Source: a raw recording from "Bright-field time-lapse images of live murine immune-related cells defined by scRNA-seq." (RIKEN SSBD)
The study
The depositors filmed single live mouse cells, isolated them with an automated cell picker and used single-cell RNA sequencing to give each cell its type. One set covers three cell lines (T cell, leukemia, hematopoietic progenitor), the other primary blood mononuclear cells.

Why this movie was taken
It is one of many recordings pairing a cell's appearance over time with its sequenced type; it was not chosen for any event. This cell was assigned to the leukemia line; the three lines were apparently imaged as a mixture (inferred from the file name). Greyscale bright field, one focal plane, 20x objective, no reporter: brightness is optical contrast and depends on focus. 30 frames, 1 min apart, 0 to 29 min. The field is 32 x 32 µm, enlarged 4x to 0.08 µm per pixel, with fixed contrast. The crop appears to be re-centred on the cell (inferred), so travel cannot be read and neighbours or debris may shift. Other cells in view are of unknown type. No treatment, stimulus or control is recorded; medium, temperature and substrate are unknown.

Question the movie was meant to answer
What do the shape, outline and internal texture of this cell look like over 29 min, and do they change?

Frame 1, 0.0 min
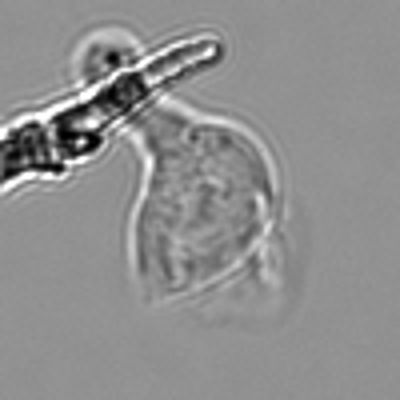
The subject is a single living mouse cell, assigned by its transcriptome to the leukemia line. Such blood-derived cells are generally held in shape by a contractile actomyosin cortex beneath the membrane, working against cytoplasmic pressure and attachment. Where the cortex weakens or detaches, the membrane can bleb; where actin polymerises against it, the cell extends protrusions. With no reporter or stimulus, the recording asks how much of this remodelling an undisturbed cell does in 29 min.

The cell is already polarised rather than round: its body, roughly 11 µm wide, narrows into a broad neck that meets a dense, rod-like object, probably a fibre or debris. The neck suggests adhesion there, with the cortex pulled taut between anchor and body, although one frame cannot separate attachment from overlap. A smooth, continuous outline and finely granular interior, probably organelles and nuclear texture, suggest an intact cell; no nuclear boundary can be identified with confidence.

At the end away from the rod, a faint, nearly texture-free lobe extends past the sharp margin. It could be a bleb, a thin protrusion or part of another cell outside the focal plane. The small round body across the rod, with one dark inclusion, is of unknown identity; it may be a cell fragment or separate vesicle.

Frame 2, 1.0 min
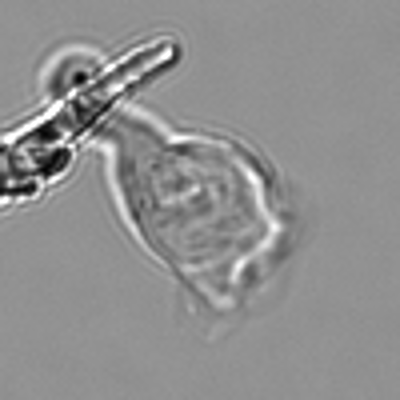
The cell is remodelling quickly, stretching away from the rod while rebuilding its far margin. Its neck is longer and its body slightly narrower, yet the neck still meets the rod at nearly the same point, which strengthens the case for adhesion over chance overlap. Either traction at the free end or cortical squeezing of the body could produce this; re-centring hides which end moved.

At the free end, the smooth curved margin has become angular and notched, with faint, texture-poor folds beyond it. This favours the earlier faint lobe being a thin protrusion of this cell, probably an actin-driven ruffle or lamella, and makes a separate out-of-focus cell less likely. Blebbing remains possible, but the angular folds fit it less well than round bulges would. The granular contents have rearranged, probably carried by the shape change, although a focus shift could contribute. The small round body kept its place beside the rod, so it is probably stuck there.

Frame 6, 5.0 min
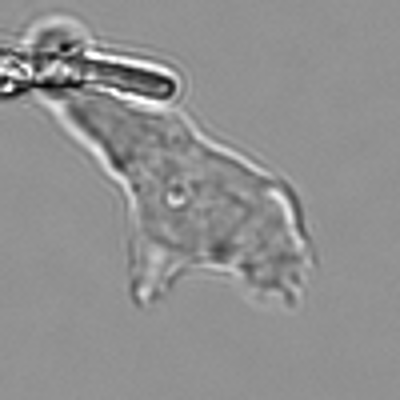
The cell keeps replacing its protrusions and ends up stretched between the rod and two new anchor-like points. Its thin veil bulged broadly from the free end at 2 min, shifted along the flank by 3 min, and gave way to a flank spike at 4 min that was gone a minute later. Such turnover fits ruffling driven by actin assembly and retraction. By 5 min two prongs flank a smooth inward-curving margin, the form a contractile cortex takes between points of adhesion, so the prongs are probably gripping the substrate.

The cell has lengthened from about 17 to 25 µm, and its contact with the rod has widened to reach near the tip. The rod swung between 3 and 5 min, its tip turning toward the cell and the round body moving with it. The cell may be pulling it through that adhesion, although fluid flow or an unseen neighbour could also turn it. A refractile spot, ring-like by 5 min, may be a vacuole, perhaps a macropinosome from ruffling.

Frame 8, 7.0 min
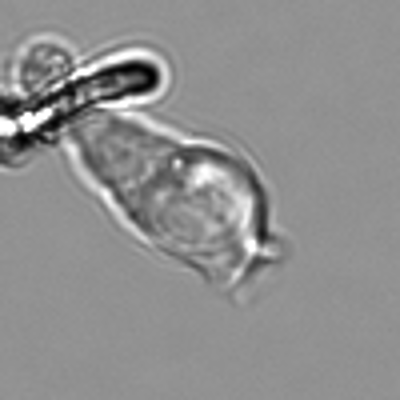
The cell gives up its stretched posture and contracts toward the rod. By 6 min the prong on the near flank has been reabsorbed and the body has become a spindle about 26 µm long, tapering to a single tail. A minute later it is about 19 µm long, with a swollen, rounded body and a short remnant of thin membrane at the free end. The prongs therefore held only briefly, if they gripped at all. Weakened adhesion followed by actomyosin shortening would explain this sequence, though cell tilt could exaggerate the shortening.

Contact with the rod narrows from about 11 to 5 µm, leaving the neck attached near its original site. As the cell lets go near the tip, the rod swings back away from it. This fits release of a pulled, flexible fibre, but passive rod motion could instead have peeled the contact open.

Curved contours in the thicker body may be a nuclear edge or membrane folds. The vacuole-like ring is still visible at 6 min, but by 7 min it cannot be matched confidently to the small bright spot.

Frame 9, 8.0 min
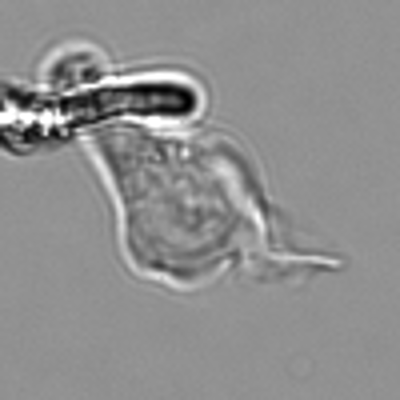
The cell switches back from contraction to spreading within a minute, so the shortening at 7 min was one phase of a repeating cycle. A thin spike about 6 µm long now projects from the free end, with faint, texture-poor membrane on both sides, so it is probably a fold or actin-bundled rib in a new veil. The body's far margin stays about 18 µm from the original neck contact, which favours outward growth, probably actin-driven, over a retraction fibre left by a withdrawing body.

The body has broadened and its strong shading has softened, consistent with flattening, though a focus change could contribute. Curved contours persist deep in the body, modestly favouring a nuclear edge over passing membrane folds.

Contact with the rod widens again to roughly 9 µm as the rod swings back toward the cell, carrying the round body. This second pairing of wider contact with a rod swing strengthens the case for mechanical coupling, but not for which one drives the other.

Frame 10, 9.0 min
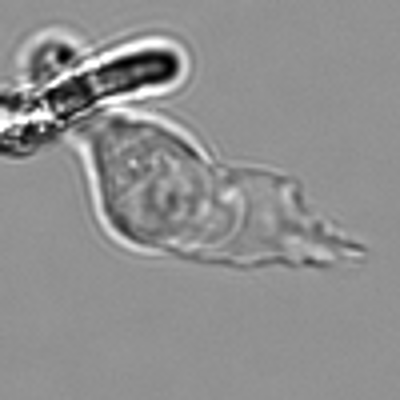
The cell turns its tentative spike into a broad, flat leading sheet, so the spreading that began at 8 min continues. The sheet is about 10 µm long and 8 µm wide at its base. It has a thin outline, almost no granules and a ragged, spiky edge, which fits a lamella filled with actin meshwork that excludes organelles. Its tip lies only about 2 µm farther from the neck than the spike's did, so growth mostly filled in around the spike, supporting its reading as a rib or fold in a veil.

The granular body meanwhile has become a smooth teardrop with steep sides, ending at a curved boundary with the sheet that may be the nuclear edge or simply where the thick body stops. A spread front and narrow rear resemble the polarity of migrating leukocytes, though re-centring hides any travel.

Contact with the rod shrinks to about 4 µm as the rod swings away with its round body. Contact and swing pair again, but here the cell also lengthens, so losing contact does not require whole-cell contraction.

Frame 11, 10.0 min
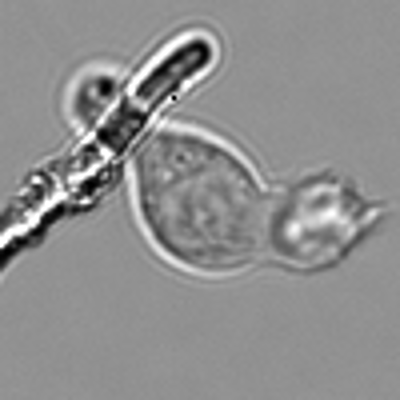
The cell gathers its broad leading sheet into a thick, knob-like lobe about 8 µm across, ending the flat spreading seen at 9 min. The lobe carries bright, coarse internal texture where the sheet was almost clear, so the veil has probably crumpled back into folds as actin retracted. Cytoplasm squeezed forward, or a front lifting from the substrate, could also thicken it. A short pointed tip remains, and the cell shortens from about 24 to 20 µm, so retraction has begun at the front.

The main body meanwhile rounds up behind a waist about 6 µm wide, probably held in by cortical tension. Cytokinesis is an unlikely explanation, because the lobe replaces a sheet present a minute earlier and neither part shows recognisable chromosomes.

The neck stays attached near its earlier site on the rod. The rod swings farther from the cell's axis without the contact narrowing clearly, which weakens the earlier link between swing and contact width.

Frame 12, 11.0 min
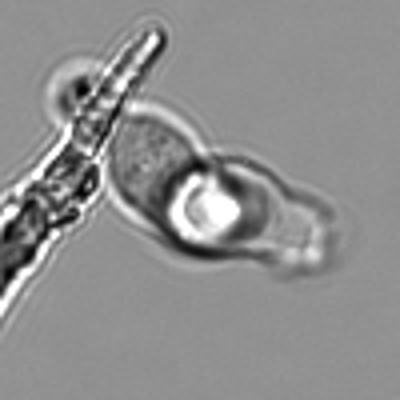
The cell reopens its gathered front into a clear, blunt lobe and shifts bulk forward, so the crumpling at 10 min was a brief pause in spreading. The new lobe holds few granules, and small bright folds at its edge fit actin ruffling. Cell length stays near 20 µm, so this is mainly internal redistribution.

The granular rear shortens as the notch of the waist moves from about 11 to 8 µm from the neck, and the waist widens. Cytoplasm, and perhaps the nucleus, is probably being squeezed forward by rear cortical contraction. Just ahead of the waist, an intensely refractile structure about 5 µm wide appears, with a smooth dome before it. A thick hump lensing light is likeliest, partly a focus effect; a large vacuole or closing ruffle is possible. The lively front argues against a dying cell.

The rod swings farther from the cell's axis while contact widens to about 6 µm, further weakening the link between swing and contact.

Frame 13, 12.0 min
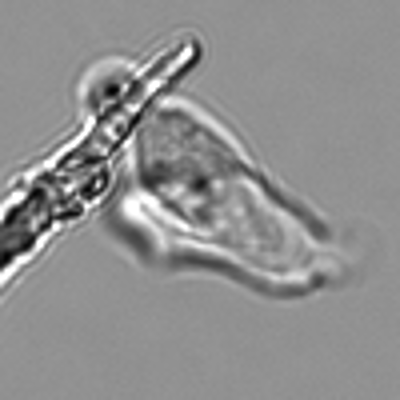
The cell relaxes its waist and spreads sideways, turning the two-part body into one broad wedge about 19 µm long. The far flank is now nearly straight, and fine granules reach into the front that was clear a minute ago. Cytoplasm has therefore probably flowed forward as cortical squeezing eased. The intensely refractile structure is gone, leaving only patchy texture, which supports a transient thick hump flattening out and weakens the case for a large, stable vacuole. A closed ruffle that collapsed, or a focus shift, remains possible.

A new smooth, texture-poor ridge runs along the near flank from beside the rod almost to the free end. Its length fits a lateral, actin-driven ruffle or folded veil better than a round bleb, though its swollen rear end could be a bleb. Protrusion is thus no longer confined to the front, where only a faint membrane remains beyond the tip.

The rear edge has straightened and peeled from part of the rod, narrowing contact to roughly 3–4 µm at its tipward side.

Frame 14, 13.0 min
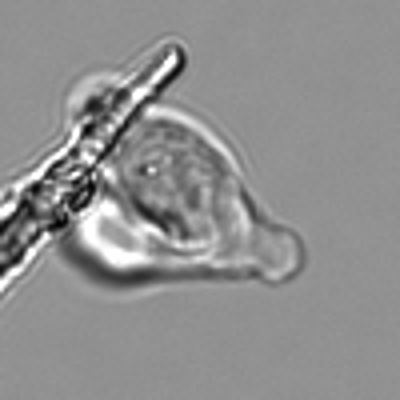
The cell draws its granular contents back toward the rod while pushing out clear lobes at both ends of its near flank. The granular region, which reached almost to the free end at 12 min, is now a rounded mass about 11 µm across. Contraction around the front probably reversed the forward flow, though thickening or tilt could contribute. Its curved front boundary lies well behind the cell edge and could mark the nucleus or just the thick body.

The swollen rear of the flank ridge has roughly doubled in width and now abuts the rod. Its smooth, granule-free form makes a pressure-driven bleb more plausible than before, although its continuity with the long ridge still allows a raised, actin-driven fold. At the free end, a rounded lobe about 4 µm across replaces the faint membrane; it could be a small bleb or blunt lamella.

The main body regains contact with the rod, from roughly 3–4 to 7 µm. The rod turns little, so contact can change without a large swing.

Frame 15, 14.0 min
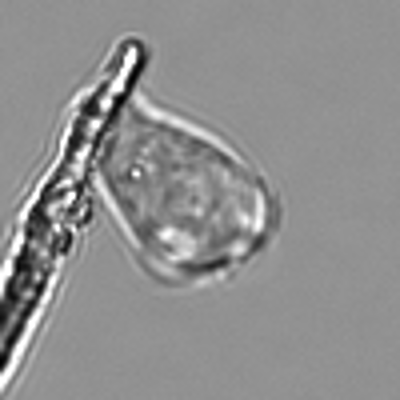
The cell takes back both clear lobes within a minute and draws itself into a compact teardrop, shortening from about 18 to 15–16 µm. The swollen flank lobe has gone without leaving an isolated remnant, and granules now lie close to a straight edge where it had abutted the rod. That contact was therefore brief. A bleb recovered by a rebuilt actomyosin cortex and a collapsing ruffle both fit this speed, so the movie still does not separate them. Bright patches and a thin, irregular rim at the free end are probably membrane folding up as it retracts.

The main body keeps about 7 µm of contact although the rod turns roughly 20° away. Its flanks run straight or slightly inward to the contact, suggesting tension held by adhesion. The round body beside the rod is now only a slight bulge, perhaps hidden as the rod rolled.

A small refractile spot persists near the contact, so it is probably a vesicle or droplet. The curved front boundary seen at 13 min is no longer distinct, weakening its reading as a nuclear edge.

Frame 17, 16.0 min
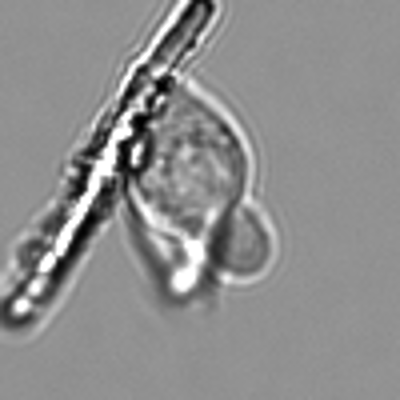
The cell stops contracting and pushes out membrane again at its free end, now in two forms at once. At 15 min the compact teardrop opens into a blunt, granule-free lobe beside sharp folds, as a ruffling lamella would. A minute later, a smooth, clear lobe about 5 by 6 µm bulges from the far flank behind a pinched base. This is the best bleb candidate so far: cortical contraction probably forces fluid through a weak or detached patch of cortex, though a blunt protrusion remains possible. Beside it, the rest of the front is drawn into a bright, dark-edged fold, probably membrane raised above the focal plane, with a thin veil reaching back toward the rod.

Contact narrows slightly as the rear margin curves away at 15 min, then widens to 9–10 µm. Its tipward edge also shifts about 2 µm from the rod's tip, so the cell may be sliding its adhesion along the rod. Rolling of the rod could contribute: a dark blob now faces the cell about 8 µm from the tip, where the round body sat on the other side. The refractile body at the contact lies where a clump was already stuck to the rod, so it is probably rod-borne. At 16 min what looks like the rod's far end appears about 30 µm from its tip, suggesting a short, loose piece the cell could move.

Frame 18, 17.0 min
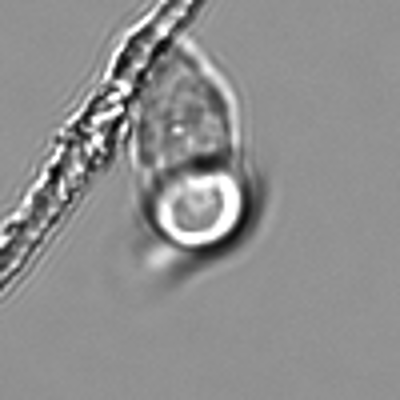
The cell pulls in its flank protrusions and gathers its free end into a rounded dome, while the granular body narrows to about 8–9 µm behind it. The smooth lobe on the far flank is gone within the minute, which suits a bleb recaptured by a contracting cortex, though it may instead have merged into the dome or rolled out of the focal plane.

The dome, about 7 µm across, has an intensely refractile rim around a grey, faintly textured centre. It recalls the structure at 11 min, so this cell probably raises thick front humps repeatedly. A cup-shaped ruffle closing over fluid, or a large vacuole, also fits the ring; focus certainly exaggerates its brightness. Blurred membrane still extends beyond it, so some protrusion persists at another height.

The cell keeps roughly 8–9 µm of contact. The rod's tip has left the field, so its distance from the contact cannot be read directly. Judged from the clump on the shaft, the tipward edge of the contact has not moved farther along the shaft, which gives no new support to sliding adhesion. The refractile clump stays beside the rod, consistent with its being rod-borne.

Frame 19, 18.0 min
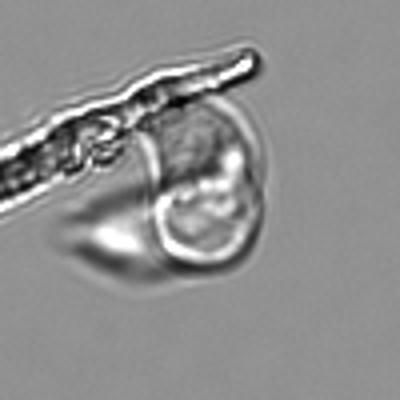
The cell shortens further toward the rod while sending a protrusion sideways, so retraction along its axis and extension at the front run together. Its body shrinks from about 17 to 13–14 µm long, probably through cortical contraction. Meanwhile the blurred membrane beyond the dome becomes a pointed flap reaching about 8 µm out on the side facing the rod's shaft. The flap is probably an actin-driven ruffle or lamella lifted out of the focal plane, although cell rotation could have swung existing membrane into that position.

The dome persists, broader at about 8 µm, but its refractile rim thins and breaks at the rear into a chain of bright spots, with folds crossing its centre. A folded hump or cup-shaped ruffle fits this better than a single sealed vacuole; focus also affects the rim.

Contact narrows from about 8 to 7 µm as the rod turns roughly 30°, its tip swinging toward the cell's flank until the rod lies nearly across the cell's long axis. The cell's own axis hardly turns, so the two rotate relative to each other. The refractile clump turns with the rod, supporting its attachment there.

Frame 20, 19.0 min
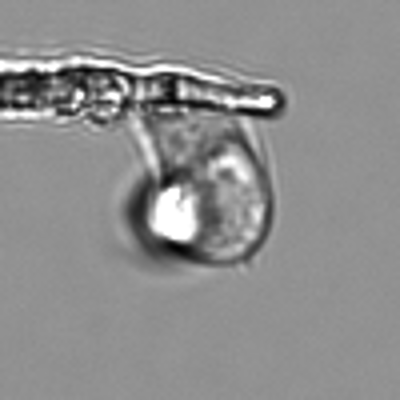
The cell withdraws its sideways flap and bunches it against the body, while gripping more of the rod. The flap, which reached about 8 µm out, is now a rounded bulge only 2–3 µm beyond the flank, next to an intensely refractile patch about 4 µm across. Its membrane and cytoplasm have probably been drawn into a thick hump by actomyosin contraction. A large vacuole or a rotation that tips the flap upward could look similar, and focus certainly exaggerates the brightness.

The dome's refractile rim has gone, leaving granular contents and a short bright arc, which favours a transient fold over a sealed vacuole. The cell stays about 12–13 µm long, so the retraction is mainly lateral.

Contact widens from about 7 to 9 µm, partly by advancing toward the rod's tip, as the rod keeps turning in the same direction by roughly another 25° and brings its tip closer to the flank. The rod's turn may press cell and rod together, or the cell may be drawing the rod in by the advancing contact. This tipward gain weakens the earlier case for steady sliding toward the shaft; the adhesive edge instead appears to peel and re-form. The nearly straight flanks leading to it suggest tension.

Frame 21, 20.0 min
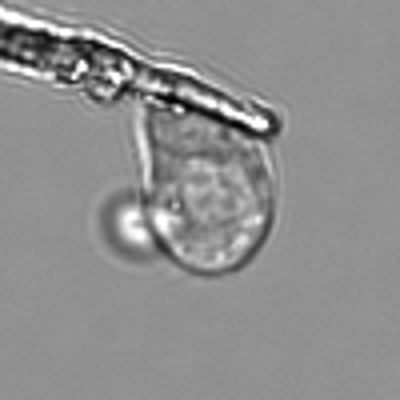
The cell settles into a smooth, broad dome as it takes back most of its lateral hump. The intensely refractile patch shrinks to a small spot inside the flank, which supports a transient thick fold over a large, stable vacuole. Just outside that spot sits a blurred, rounded knob about 5 µm across, probably the flap's remnant drawn into a bleb-like bulge at another height. A shed vesicle or passing debris is less likely, because the knob lies where the flap was bunched.

The body stays about 13 µm long but looks evenly granular, so its contents have probably redistributed as the hump collapsed, with some help from focus. A rounded, mottled region about 6 µm across now lies mid-body, a reasonable candidate for the nucleus. Small bright spots line the free margin, perhaps vesicles or membrane folds.

Contact widens slightly to about 10 µm, nearly reaching the rod's tip, as the rod turns roughly 15° toward the cell on that side. The adhesive edge is still advancing tipward, further weakening steady sliding toward the shaft.

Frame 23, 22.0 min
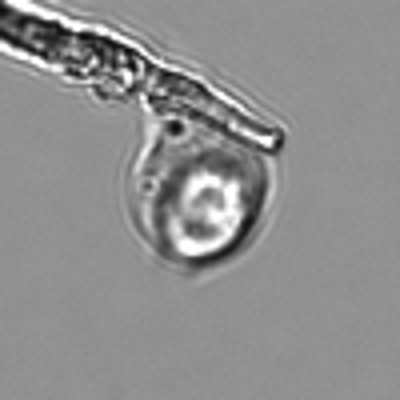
The cell rounds up and then reaches back along the rod, switching from retraction to renewed attachment. At 21 min it is nearly circular, about 12 µm across, and the blurred knob has shrunk to faint wisps outside the near flank. That supports the knob being a bleb or folded protrusion taken back by the cortex. The rear margin curves away from the rod on the shaft side, narrowing contact to about 6–7 µm.

By 22 min a pointed foot rejoins the rod there, widening contact to about 10–11 µm, with an inward-curving flank that suggests tension. Body contents gather into a refractile, ring-like mound about 6 µm across, leaving a clear, thin skirt on the near flank. This is probably another thick hump; a vacuole is possible, and focus exaggerates the ring.

A round dark inclusion first shows at 21 min just inside the contact and is still there at 22 min. It may be a vesicle or droplet of the cell. It also lies about 8 µm from the rod's tip, matching the dark core of the round body stuck there until 13 min, so the cell may instead be covering or engulfing that body. The candidate nucleus is not distinct at 21 min, weakening that reading.

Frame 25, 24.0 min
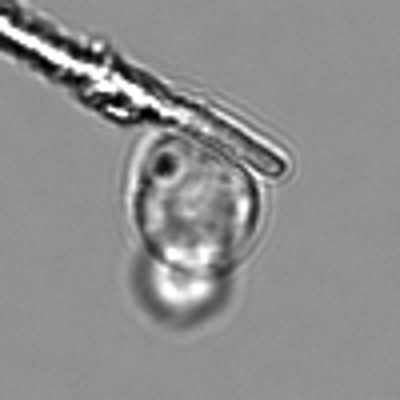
The cell dismantles its ring-like mound and puts out a new front away from the rod. By 23 min the body is round and coarsely granular, about 12 µm across, so the mound was again a transient hump rather than a lasting vacuole. A blurred, streaked flap, probably an actin-driven fold lifted off the focal plane, reaches out near the flank. By 24 min a rounded lobe about 8 µm wide extends roughly 5 µm beyond a body narrowed to about 10 µm. Cortical squeezing of the body may be driving cytoplasm into it, as in a large bleb, but an upright lamella seen out of focus fits too. The body's margin shows across its base, so a separate cell at another height cannot be excluded, although the preceding flap favours a protrusion.

The pointed foot on the shaft side thins and is withdrawn by 24 min, narrowing contact to about 8 µm. The dark inclusion draws away from the rod, from about 2.5 µm off its midline at 22 min to 4.5 µm at 24 min, and now lies well inside the cell's outline. That fits a vesicle or droplet moving inward, or a rod-borne body the cell has taken up; with one focal plane, lying on the cell's surface is also possible.

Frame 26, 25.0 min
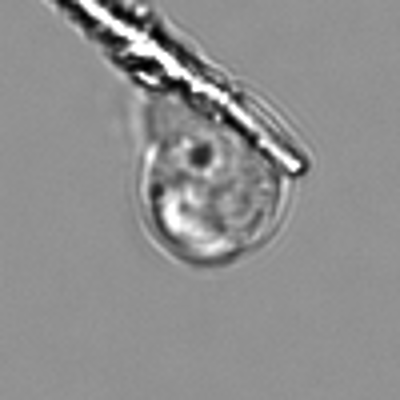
The cell takes back the lobe at its free end and spreads again along the rod, swapping protrusion away from its anchor for protrusion over it. The lobe, about 5 µm long at 24 min, is gone within a minute, leaving a smooth, rounded margin with a refractile crescent just inside where it had joined. This fits a bleb or raised fold drawn back by the actomyosin cortex, its membrane and cytoplasm piling up there; a separate cell drifting off, or the lobe rotating beneath the body, is less likely but not excluded.

On the shaft side, a thin, nearly granule-free wedge now bridges roughly 4 µm from the granular body to the rod. Apparent contact widens from about 8 to 13 µm, reaching almost to the tip, although some of this may be overlap. The wedge is probably an actin-filled foot, much like the one at 22 min, its straight edge suggesting tension.

The dark inclusion shifts inward from the shaft-side flank, from about 2 to 4 µm, but comes no farther from the rod. A second, smaller inclusion now shows at that flank. Both could be vesicles or droplets, though uptake of a rod-borne body remains possible for the larger one.

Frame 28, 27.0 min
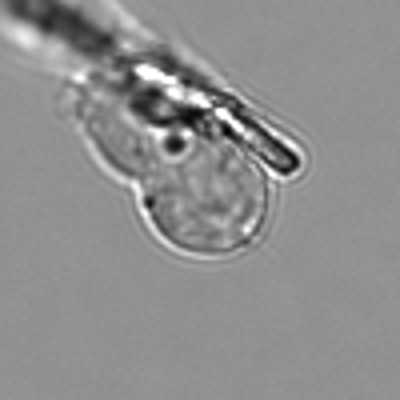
The cell turns its thin wedge into a large, rounded lobe that extends beside the rod toward the shaft, while its free end stays smooth and quiet. By 26 min the lobe is about 6 µm across, smooth and poor in granules, with a pinched base. This suggests cortical pressure driving cytoplasm into a bleb-like bulge, although a blunt actin-driven front also fits. A minute later it reaches farther along the rod, opens more broadly into the body and carries small ragged folds at its leading end. That favours actin-driven spreading at this stage, perhaps in a bulge that began as a bleb.

The rod begins to tilt: its shaft blurs more with distance while its tip and the cell's margin stay sharp. The shaft is therefore probably leaving the plane of the lobe, so the apparent contact of 13 to 18 µm may be largely overlap and does not show firmer attachment.

The body stays rounded, about 10–11 µm wide, and loses its refractile crescent, consistent with a transient fold relaxing. The dark inclusion shifts about 1 µm toward the lobe's base and a smaller one persists at the flank; both move with the body, as vesicles, droplets or engulfed material would.

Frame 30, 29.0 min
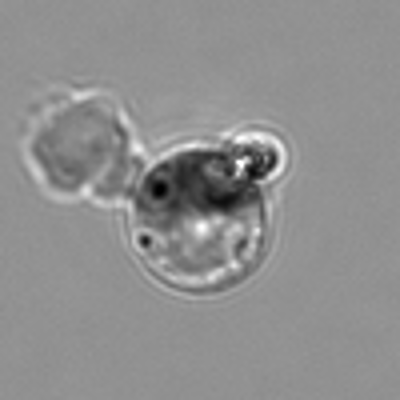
The cell keeps its lobe extended and pinches its base while the rod tips away, so the lobe does not need the shaft beside it to persist. By 28 min a sharp constriction separates it from a rounded body about 11 µm wide. A minute later it is about 7–8 µm across, joined by a short, narrower neck, and remains extended with the long shaft no longer beside it. Cortical tension at the neck, with pressure-driven inflow, fits a large bleb; its ragged, folded rim suggests that actin also shapes the edge. It has now lasted at least 3 min, longer than the roughly 1 min cycle used in a model of ordinary blebs (PMC4632591), which favours some actin support. Nothing shows it detaching.

The rod now appears as a refractile stub at the cell's edge, with heavy shading over the adjacent half of the body. It has probably tipped steeply out of the focal plane, so the shading is optical rather than a cytoplasmic change. Earlier contact widths, including 18 µm, may therefore partly reflect tilt and overlap rather than adhesion.

Both dark inclusions stay with the body as the rod tips away, so neither is still held by the rod; vesicles, droplets or engulfed material all fit. The continued remodelling argues for a living cell to the end.

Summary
This leukemia-line cell appears to remodel through competition between cortical contraction, protrusion and attachment to a rod, probably a loose fibre about 30 µm long. Actin and myosin are inferred, since neither was labelled. Early on, the cell pulled out from a neck on the rod, becoming a 26 µm spindle at 6 min, shortened to 19 µm by 7 min, then spread a ragged, granule-poor sheet at 9 min. It gathered that sheet in at 10 min, and granular contents shifted forward by 12 min and back by 13 min, as cortical squeezing would produce. It was a compact teardrop at 14 min. From 15 to 24 min, ruffle-like folds and smooth, bleb-like lobes came and went, mostly within 1–2 min, while the body became a dome (20 min) and nearly a circle (21 min). A wedge along the rod appeared at 25 min and became a lobe by 26 min, pinched at its base but still joined at 29 min. Contact with the rod widened and narrowed repeatedly, and the rod turned about 70° in one direction from 17 to 20 min. The rod tilted out of plane from 26 min, so the true extent of late contact is uncertain.

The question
The movie answers clearly for shape and outline: both change from minute to minute. The cell goes from a necked body (0 min) to a sheet-bearing teardrop (9 min), compact teardrop (14 min), smooth dome (20 min) and round body with a pinched lobe (29 min). Overall, the main body becomes rounder, but protrusion never stops.

It answers only partly for texture. Granules stay out of thin protrusions and move with the body, and refractile humps or rings come and go (11, 17, 22 min). Focus, tilt and rod shading confound finer changes, especially at 29 min, and no nucleus is reliably resolved.

One cell cannot show what is typical of the line. Three other cells of this line, recorded without a rod, kept compact bodies (length no more than about 1.3 times width) while small ruffles, spikes and occasional blebs came and went. Rapid protrusion is thus shared, whereas the stretched, necked forms here probably depend on the rod.

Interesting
1. Two protrusion styles. Ragged sheets (9 min) and smooth, pinched lobes (16, 26–29 min) suggest one cell uses both actin-driven spreading and pressure-driven blebbing. Confidence is moderate; the final lobe outlasts most others and has a ragged rim. Test with live F-actin and membrane markers, plus Arp2/3 or myosin II inhibition.

2. Mechanical coupling to the rod. From 3 to 9 min contact was wider whenever the rod's tip turned toward the cell, then the pairing became inconsistent. The cell may pull the rod, or a moving rod may simply lie against and peel from the cell. Macrophages extend and withdraw membrane along coated microneedles (PMC13117700), so attempted engulfment is a reasonable guess. Confidence is high for a lasting association, low for who drives it. Test with calibrated fibres, still medium, and rods without cells.

3. Recurring refractile humps. They appeared near 11, 17 and 22 min and faded or broke up within about 1–2 min, so folded membrane is likelier than lasting vacuoles; brief macropinocytic cups remain possible. Confidence is low to moderate. Test with z-stacks and fluorescent dextran uptake.

4. Possible uptake from the rod. A dark inclusion showed inside the contact at 21 min, at the same distance along the rod as the dark-cored body stuck there until 13 min. It moved into the cell's outline by 24 min and stayed with the cell when the rod tipped away. Confidence is low, because the body was not followed from 17 to 20 min and rod-free cells also carry dark inclusions. Test with labelled particles on the fibre.

